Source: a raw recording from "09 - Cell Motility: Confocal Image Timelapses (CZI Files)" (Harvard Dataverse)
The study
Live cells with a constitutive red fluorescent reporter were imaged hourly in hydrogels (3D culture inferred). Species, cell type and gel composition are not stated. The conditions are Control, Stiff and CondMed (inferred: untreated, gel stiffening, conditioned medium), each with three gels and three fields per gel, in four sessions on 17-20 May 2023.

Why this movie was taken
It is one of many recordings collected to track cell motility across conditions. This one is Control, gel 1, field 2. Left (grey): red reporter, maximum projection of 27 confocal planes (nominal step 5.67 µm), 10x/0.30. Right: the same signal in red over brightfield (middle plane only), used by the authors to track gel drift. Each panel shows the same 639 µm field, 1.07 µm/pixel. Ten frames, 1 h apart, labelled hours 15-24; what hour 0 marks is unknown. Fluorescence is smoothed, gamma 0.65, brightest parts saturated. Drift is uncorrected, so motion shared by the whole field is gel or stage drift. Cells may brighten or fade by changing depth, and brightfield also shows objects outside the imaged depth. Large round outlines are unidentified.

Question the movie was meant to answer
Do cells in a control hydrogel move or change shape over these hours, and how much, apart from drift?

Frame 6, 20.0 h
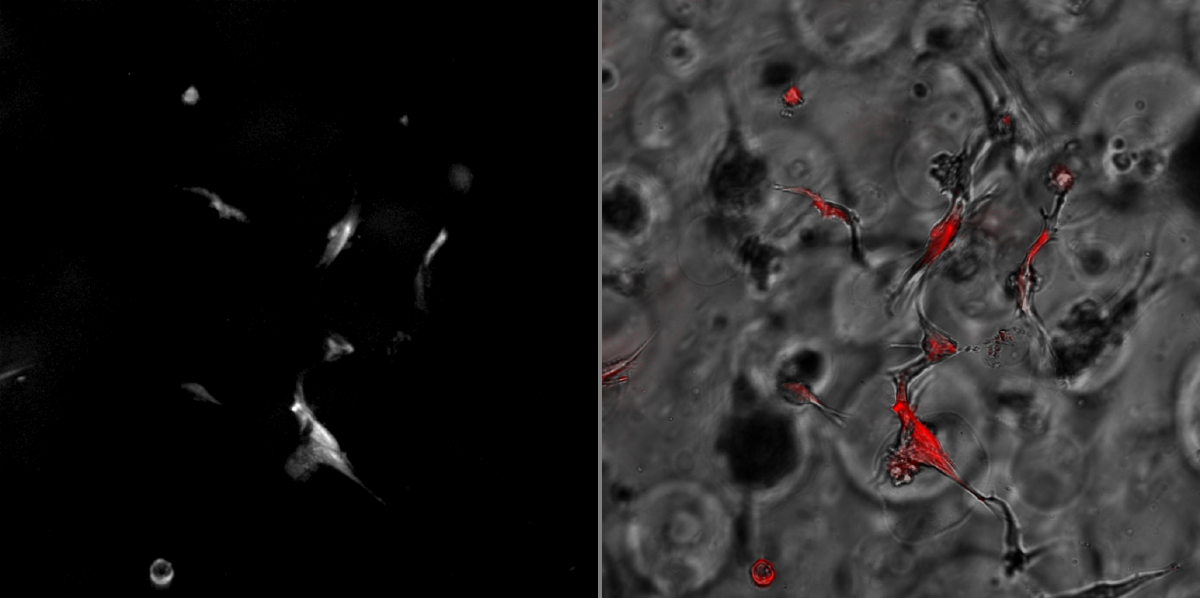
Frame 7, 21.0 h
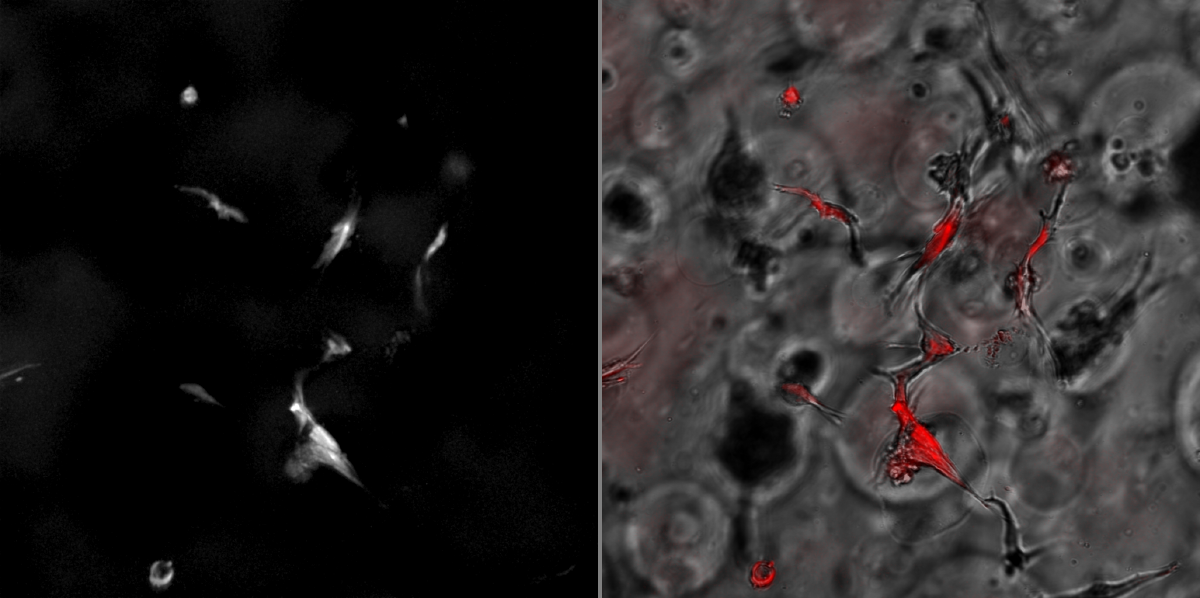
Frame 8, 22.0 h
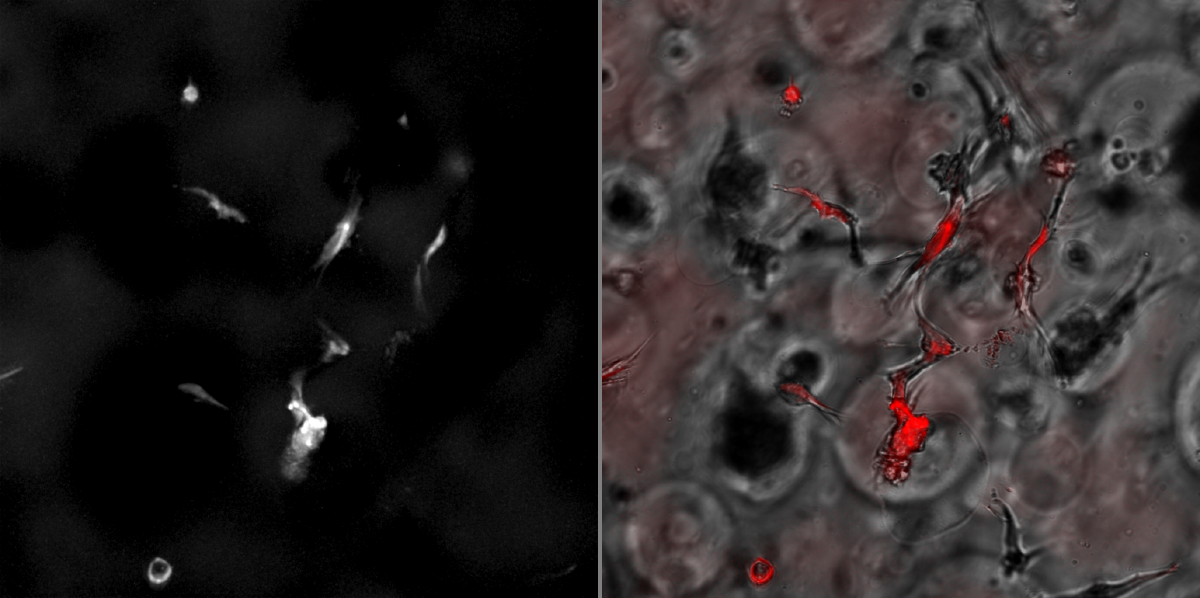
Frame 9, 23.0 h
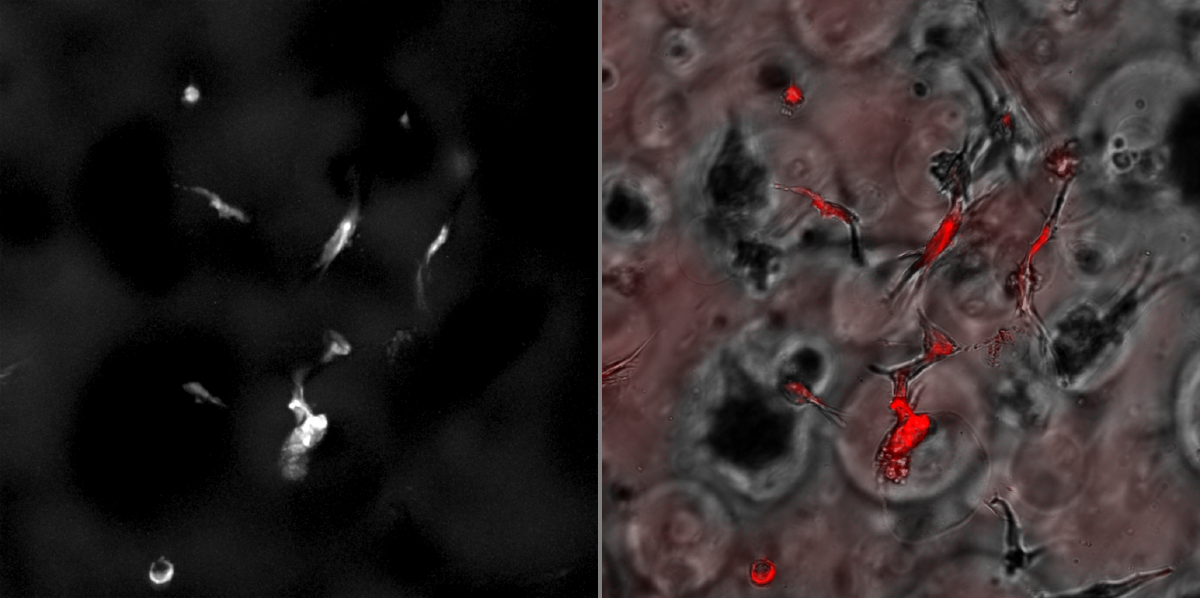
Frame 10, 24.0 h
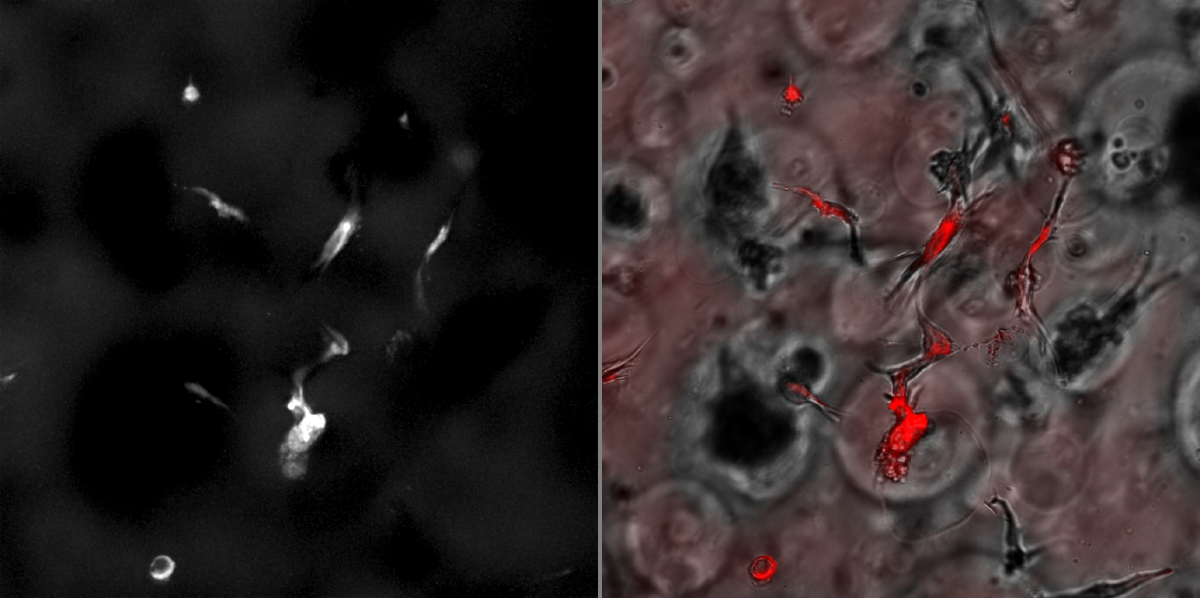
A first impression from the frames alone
Rapid one-sided collapse of a stretched cell that then stays lobed, without rounding or re-extending. Frames: the lower arm slips and thins at 21 h, shortens by about 70 µm by 22 h, and the cell is then a bright lobed mass with its upper neck still attached through 24 h. Established knowledge: loss of adhesion under myosin tension can cause fast recoil, and migrating cells usually re-extend afterwards. Inference: this was a tension-driven detachment that did not become a migration step, or the start of injury or death. The lasting lobes without division are not explained by a simple adhesion slip.

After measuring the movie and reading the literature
A stretched cell abruptly loses one attachment
One cell stretched between two attachments in a gel lost its hold at one end within an hour, shrank toward the other end, and stayed compact for the remaining two hours of the recording; a small springing apart of the two attachment points suggests that it had been under tension.

What could not be tested comes first: there is no viability marker, force or myosin test, z-stack or minute-scale imaging, so cause and mechanism are inferred. The claim covers 1 event in 1 cell, among 353 scanned cell-intervals in six movies.

The largest labelled cell lies inside a round outline, held above by a neck and at the lower right by a long arm that ends on a dark stalk outside the outline. Over 15-20 h the outer arm thins from about 12 to 5 µm, while the part nearer the neck widens and the mid-arm does not thin. Between 21 and 22 h the arm is lost: lit length falls from 106 to 45 µm, outline overlap to 0.41 against 0.85-0.93 in the other eight intervals, and the centroid moves 17 µm.

Projection is not the cause: the independent brightfield plane also loses the arm and shows a frayed fragment at the stalk. Drift was about 0.1-0.2 px. Saturation and field-wide brightening do exaggerate how bright the compact mass looks.

Was the arm taut? The neck and the stalk moved apart in that hour, by 1.1 and 1.5 µm. In a re-test, 16 of 16 neck/anchor window pairs showed their largest positive separation then, falling with distance from the cell. These pairs overlap, five had a larger negative change at another time, and random background pairs reach similar values in 2-5% of cases. Windows beside a reshaping cell may also be biased. The bend of the anchor had shifted in the hour before, which fits slip or slow yielding before the loss. Tension is therefore supported, not shown, and myosin is untested.

Injury is not excluded. The cell's signal was 6-10% below the median change of six other objects at 22-24 h, with 181-341 saturated pixels pulling it down; there is no large loss. The lobed look is partly a granular body present from 15 h, and the neck still tethers the cell. Two hours cannot show a lasting failure to re-extend.

None of the five other movies (289 cell-intervals, three conditions) has a comparable event; the next largest is a small dim cell that reshapes and fades. No condition effect can be tested.

No source paper was found. The nearest opened paper, PMC6414652, reports stretched cells in 3D matrices whose trailing adhesions fail, with sudden recoil. PMC10165398 shows compaction after partial adhesion loss. What is left as new is detail of a single case, so I score it low.

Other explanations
1. Active retraction over tens of minutes, contact loss following (about 15%). For: earlier outer-arm thinning, widening near the neck, anchor shift at 20-21 h. Against: main separation in the loss interval.
2. Injury or death as the cause (about 8%). For: lobed granular mass; signal 6-10% below other objects. Against: no large signal loss, deficit in the direction saturation gives, granular body predates it. No viability test, so not excluded.
3. Arm tilted out of depth (<3%). Against: gone in brightfield while the round outline stays matched at 0.99.
4. Second cell moving in (<3% as cause). A neighbour body is part of the lobed mass but was present from 15 h.
5. Drift, splice or display (<2%). Against; other cells did not collapse.
6. Mitotic rounding (<2%). No sphere or daughters by 24 h.

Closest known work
Nearest: PMC6414652 (opened at passages), 'slingshot' migration in synthetic 3D fibre matrices. Same: stagnant stretched cell, adhesion failure at one end, sudden recoil of matrix and cell, cell material left in the matrix; it cites an older report of elastic recoil after trailing-edge detachment in chick fibroblasts on glass. Differs: many cells, forces measured, aligned fibres, forward translation.
PMC10165398 (opened at passages): partial loss of adhesion triggers contraction and rounding with retraction fibres. Differs: enzyme-triggered, ends in rounding.
PMC6863396 (not opened; abstract): rear retraction in 3D matrix controlled by membrane tension; fast-moving cells.
PMC9980292 (opened at passages): lung fibroblasts in a synthetic hydrogel; no link to this deposit established.
Left as new: only details of one case, namely an anchor on an unlabelled stalk and no onward movement in 2 h.

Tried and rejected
- Fluorescence tracking of the neck gave more than 10 px at 21-22 h: rejected, the cell itself changed shape.
- My earlier wording that both ends recoiled, as shown: weakened after the background-pair test.
- My earlier wording that width fell about 75 µm from the neck: wrong; corrected to about 91 µm.
- Single ring cell as brightness reference, giving 6.4 then 5.4: replaced by six objects; that ring cell brightened more than the rest at 23-24 h. Two further objects, one at the edge and one dim, were unstable and left out.
- Fixed-threshold tip position: unreliable under field-wide fading.
- Apparent cell loss in the Stiff movie: gradual fade at constant position.
- Volume: not measurable in saturated projections.

